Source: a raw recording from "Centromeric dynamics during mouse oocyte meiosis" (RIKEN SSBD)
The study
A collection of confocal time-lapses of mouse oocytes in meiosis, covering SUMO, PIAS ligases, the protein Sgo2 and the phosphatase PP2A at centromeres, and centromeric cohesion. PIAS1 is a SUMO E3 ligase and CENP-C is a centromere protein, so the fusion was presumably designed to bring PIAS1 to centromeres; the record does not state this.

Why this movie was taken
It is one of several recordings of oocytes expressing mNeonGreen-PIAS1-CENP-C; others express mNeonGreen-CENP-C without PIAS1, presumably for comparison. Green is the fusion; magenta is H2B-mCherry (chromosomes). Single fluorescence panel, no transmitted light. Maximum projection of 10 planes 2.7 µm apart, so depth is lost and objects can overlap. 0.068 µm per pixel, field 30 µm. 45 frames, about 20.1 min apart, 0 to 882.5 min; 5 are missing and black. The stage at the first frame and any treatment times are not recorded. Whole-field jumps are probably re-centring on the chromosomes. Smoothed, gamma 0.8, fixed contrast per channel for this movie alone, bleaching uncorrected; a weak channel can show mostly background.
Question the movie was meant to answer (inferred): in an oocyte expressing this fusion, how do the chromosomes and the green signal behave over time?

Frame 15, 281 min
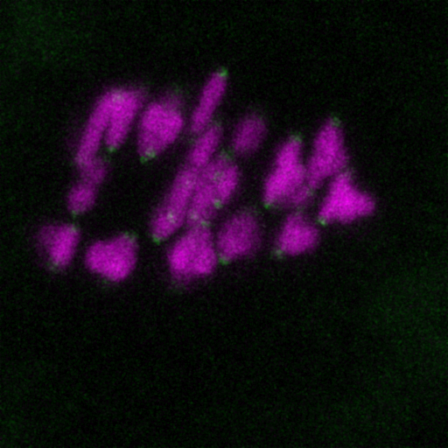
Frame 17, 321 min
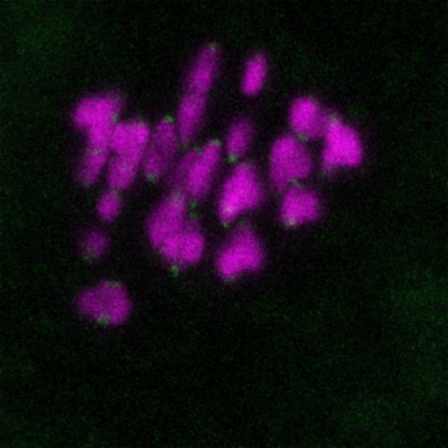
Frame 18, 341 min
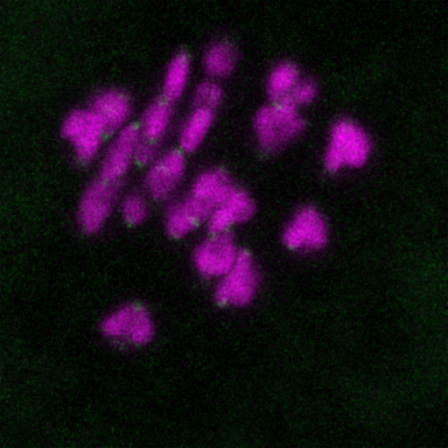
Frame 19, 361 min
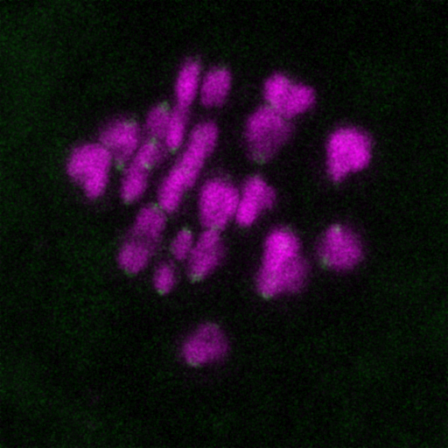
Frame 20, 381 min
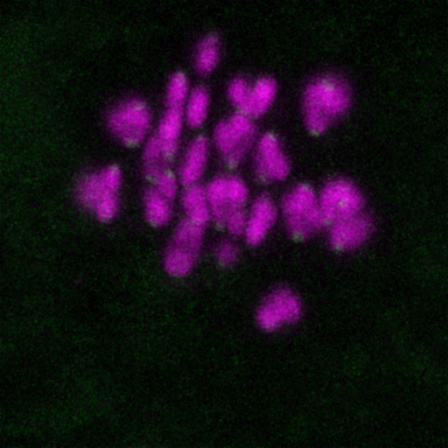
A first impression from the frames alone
Bivalents in the interior are slender and stretched while those on the flanks stay compact and wedge-shaped. Seen: at 301-381 min the middle of the group holds thin parallel rods, some with foci at both ends, whereas outer bivalents, especially on one flank, are short, thick, often triangular, and look brighter. The notes treated this as attachment varying from one bivalent to the next, but the difference follows position. Inference: kinetochore fibres may pull harder near the spindle axis, small bivalents may sort inward and large ones outward, or bivalents with a terminal chiasma may stretch more than those with interstitial or double chiasmata. If fusion-driven weakening of arm cohesion were involved, interior bivalents would be the ones showing it.

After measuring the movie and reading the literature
Chromosome pairs at plate edges bulge outward
In five dividing mouse egg cells, paired chromosomes at the edge of the group mostly bulge outward and look somewhat broader than those in the middle, but they are not measurably shorter, and cells without the added PIAS1 show it too; the cause was not tested.

Against the finding first. The first reader described interior bivalents as stretched and flank ones as compact and brighter. Length along the spindle axis does not depend significantly on perpendicular offset in any of five oocytes, and brightness has no stable sign. The tests that would settle the cause, 3D outlines, inter-kinetochore distance and labelled microtubules, cannot be run on these projections.

What is seen is a modest difference in outline. Between 301 and 381 min thin rods lie mostly in the middle and left, and broad, often triangular bivalents on the right and lower flank. Over frames 17-20 aspect ratio falls with distance from the group centre (-0.45) and width rises (+0.43), but the same bivalents are counted repeatedly, and no single frame is significant for aspect ratio against perpendicular offset. The right flank carries most of the effect.

One frame per oocyte, aspect ratio falls with distance in 5 of 5, significantly in 2 of 5; against perpendicular offset in 0 of 5 significantly, and in L3 the sign is reversed. The clearer feature is an outward bulge: the centroid lies outward of the line joining the ends in 30 of 34 outer objects against 30 of 49 inner ones, and in 13 of 14 against 8 of 15 objects that touch no neighbour. Four of five oocytes beat shuffled positions. L1 does not, and in L3 inner objects bulge outward as often.

Both CENP-C-only oocytes show it, so the PIAS1 fusion is not needed. The simplest reading is geometry: rim arms are free to splay outward, interior arms are aligned by fibres and neighbours. This is inference; foci on the spindle-facing edge were judged by eye only.

Size sorting remains open. Summed H2B rises with offset (+0.34) and holding it fixed reverses the width trend in two of five oocytes, yet views close to end-on show no size trend. Maximum projection could produce part of the result: tilted bivalents look short, top and bottom rim bivalents fall in the middle, and summed H2B is not a volume. Hand merging and the choice of clear bivalents could too. Coherence is steady in frames 16-20 and falls at 21-22.

The nearest opened paper, PMC12457643, reports inner-outer differences in pulling and stretching, and no spatial bias of inter-kinetochore distance in controls, which agrees with the flat length trend. The source paper was not found. What is left as possibly new is small: outline by position without a length difference, in five oocytes, with two exceptions.

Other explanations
The rivals overlap and need not add up to 100%.
1. Stronger pulling in the inner spindle, rim bivalents stretching later (about 20% as a contributor). For: published inner bias in timing and pulling force (quoted in PMC12457643). Against: no length trend with |u| in 0 of 5 oocytes at p<0.05; that paper also finds no spatial bias in inter-kinetochore distance in control metaphase. Needed test, inter-kinetochore distance in 3D: cannot be run.
2. Small bivalents inward, large outward (about 30%). For: summed H2B rises with |u| over five oocytes (+0.34, p=0.002), and after holding it fixed the width trend reverses in main f18 and L3 but stays in L16 (+0.61), L18 (+0.19) and L1 (+0.15). Against: area vs r in views close to end-on is -0.02, +0.17, +0.11, +0.09, all p>0.48, with inner objects partly merged. Summed H2B from a maximum projection is not a volume. Needed test, chromosome identity or 3D volume: cannot be run.
3. Depth tilt or turning spindle (about 25%). For: coherence falls from f21. Against: steady in f16-20, and tilt alone gives no reason for an outward bulge. Needed test, z-stacks: cannot be run.
4. Chiasma number or position (under 15%): untestable here.
5. Fusion-driven loss of arm cohesion (under 5%): both controls show the shape trend.
6. Segmentation artefact (about 15%): hand merging, unblinded, with cuts on the crowded side. Against: isolated objects still bulge outward, 13/14.

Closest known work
Nearest opened: PMC12457643 (Kif11-haploinsufficient oocytes, EMBO Rep 2025). Same: inner vs outer equator of the mouse oocyte meiosis I spindle; quotes Takenouchi 2024 that inner bivalents stretch earlier, oscillate more and have larger centromere-to-kinetochore distances; with reduced KIF11 only inner bivalents stretch (Fig 4). Differs: 3D inter-kinetochore distance, with no spatial bias in controls; the passages read do not discuss chromatin outline. Left as possibly new: only the outward bulge and broader outline at the rim without a length difference.
Takenouchi, Sakakibara, Kitajima 2024, Science 385:eadn5529, 'Live chromosome identifying and tracking reveals size-based spatial pathway of meiotic errors in oocytes': not opened; title and citing sentences only. It may already show the outline.
PMC4507009 (Sakakibara 2015; passages): 3D kinetochore tracking, hyperstretched bivalents with age; no outline by position in the passages read.
PMC11423871 (chromosome repulsion; passages): voids and spacing across the plate, MII.
Kitajima 2011 (prometaphase belt), cited in PMC12457643: not opened.

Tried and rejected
Automatic watershed split or fused bivalents, so pieces were merged by hand, unblinded. Green-focus detection in the main movie mostly picked up noise, so inter-kinetochore distance was not measured. Mean H2B has no stable sign. Views close to end-on as a size test: no trend, but main f22 and L16 f34 are under-segmented (16 and 12 objects), and L16 f34 may be after anaphase. Coherence as a tilt measure is informative for main, L16 and L1 but low in L18 and L3. My first version called the aspect-ratio trend repeated in 4 of 5 movies; per-oocyte tests do not support that wording, and it is withdrawn. The aspect ratio uses each object's own long axis; the axis-based length/width ratio vs |u| is +0.09 in main f18, -0.59 in L16, -0.37 in L18, -0.09 in L1 and -0.28 in L3, p<0.05 only in L16.

